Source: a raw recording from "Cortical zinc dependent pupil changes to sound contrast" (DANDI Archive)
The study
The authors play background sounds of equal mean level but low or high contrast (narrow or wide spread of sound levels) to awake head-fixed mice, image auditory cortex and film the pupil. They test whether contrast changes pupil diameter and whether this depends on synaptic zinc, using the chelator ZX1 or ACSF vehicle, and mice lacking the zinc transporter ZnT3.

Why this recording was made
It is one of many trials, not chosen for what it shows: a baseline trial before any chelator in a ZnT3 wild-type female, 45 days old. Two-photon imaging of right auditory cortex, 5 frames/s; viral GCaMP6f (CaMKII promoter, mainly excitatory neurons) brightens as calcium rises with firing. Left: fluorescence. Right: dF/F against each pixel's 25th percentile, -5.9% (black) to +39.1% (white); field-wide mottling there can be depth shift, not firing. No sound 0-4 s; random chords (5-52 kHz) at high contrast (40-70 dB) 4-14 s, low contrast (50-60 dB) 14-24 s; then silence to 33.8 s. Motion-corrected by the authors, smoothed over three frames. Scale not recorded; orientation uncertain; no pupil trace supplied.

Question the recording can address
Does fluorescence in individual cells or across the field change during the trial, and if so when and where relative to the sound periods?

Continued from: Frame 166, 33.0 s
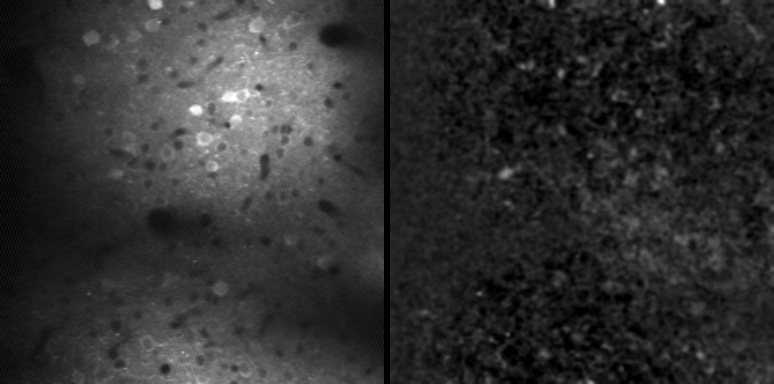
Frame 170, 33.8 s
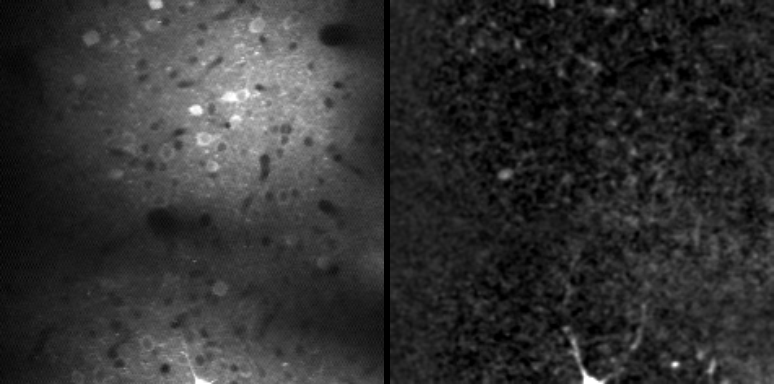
A neuron cut off by the lower edge fires strongly in the trial's last half-second, more than 9 s after the sound ended. Its signal is a small spot at 33.2 s and saturates by 33.4 s, with a thick process lighting up above it. By 33.6 s a thinner extension and a separate curved branch have joined, and all persist to 33.8 s. A burst invading the dendrites would explain this, although the curved branch's connection to the soma is faint. Soma and process also stand out in raw fluorescence while nearby ring-shaped cells stay put, so movement alone is unlikely. Compact spots nearby may be its dendrites or other active structures.

The upper-margin neuron regains a round outline from 33.4 s while still modestly raised, supporting focus loss as part of its earlier drop. The diffuse neuropil rise mostly subsides.

Across this trial, individual neurons fire at scattered times, some most strongly in silence. One compact structure at the lower edge was raised only while sound played, and the whole field brightened during sound and dimmed afterwards. That field-wide change followed the shifts in focus closely, so it is not clear evidence of a network response, and one trial cannot exclude a smaller effect of contrast.

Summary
In auditory cortex, spikes admit calcium into excitatory neurons and GCaMP6f reports it; pumps and exchangers then clear it. Zinc signalling is intact here, but nothing in the movie reports zinc.

A ring-shaped edge neuron and one at the upper tissue's margin were active before any sound and soon faded. At sound onset a compact structure at the lower edge rose from baseline to nearly 20% within about 0.4 s, fluctuated through both contrasts and was gone by 24.8 s. At the same moment the image changed more abruptly than at any other time in the trial, with somata blurring. Lower neurons had transients from 6.0 s, one firing again at 10.6–13.8 s. A neuron in the shaded lower tissue rose from about 12.4 s, dipped near 18 s and stayed raised until about 33 s. The strongest bursts came in silence: the upper-margin neuron again at 27.4 s, two others at 29.2 s and one at the lower edge at 33.4 s, each with dendrite-like processes.

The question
Fluorescence does change, in single cells and across the field, but the movie only partly ties this to sound. Most cells fire at scattered times: 0 s, 6–14 s, 21.6 s and 26–34 s. The lower-edge structure follows the sound best, averaging about 13% in high and 20% in low contrast and near zero in silence. The field is about 3% brighter than before sound during high contrast and 6.5% during low contrast, then falls after 24 s. However, the brightening before low contrast starts at about 13 s, before the switch, and field brightness tracks the change in image detail closely (r = -0.92). A depth shift therefore probably explains much of it. It could also hide or mimic responses, and one trial cannot establish a contrast effect.

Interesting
1. The tissue shifts abruptly at sound onset. A similar jump occurs in two of three other mice whose trials began with high contrast, and less clearly in two that began with low contrast; their brightness moves in opposite directions. Sound-triggered body movement, known in mice (PMC13326863), would explain this. I am fairly confident of the shift, less of its cause. Motion tracking, a calcium-insensitive marker and volumetric imaging would test it.

2. The lower-edge structure is raised only during sound. Its swings do not follow the focus changes closely, so I moderately favour sound-driven firing in a dendrite or grazed soma, but refocusing remains possible. Repeated trials would separate these.

3. The shaded lower neuron stays raised for about 20 s across both contrasts and silence, with one dip. This probably reflects repeated firing, perhaps linked to internal state; slow calcium clearance is less likely. Targeted electrical recording with pupil and running measurements would test it.

4. Strong somatic signals light up adjoining processes, most clearly at 33.4–33.8 s. Back-propagating spikes or dendritic spikes could explain this. Faster imaging of soma and dendrites with somatic recording could separate them.

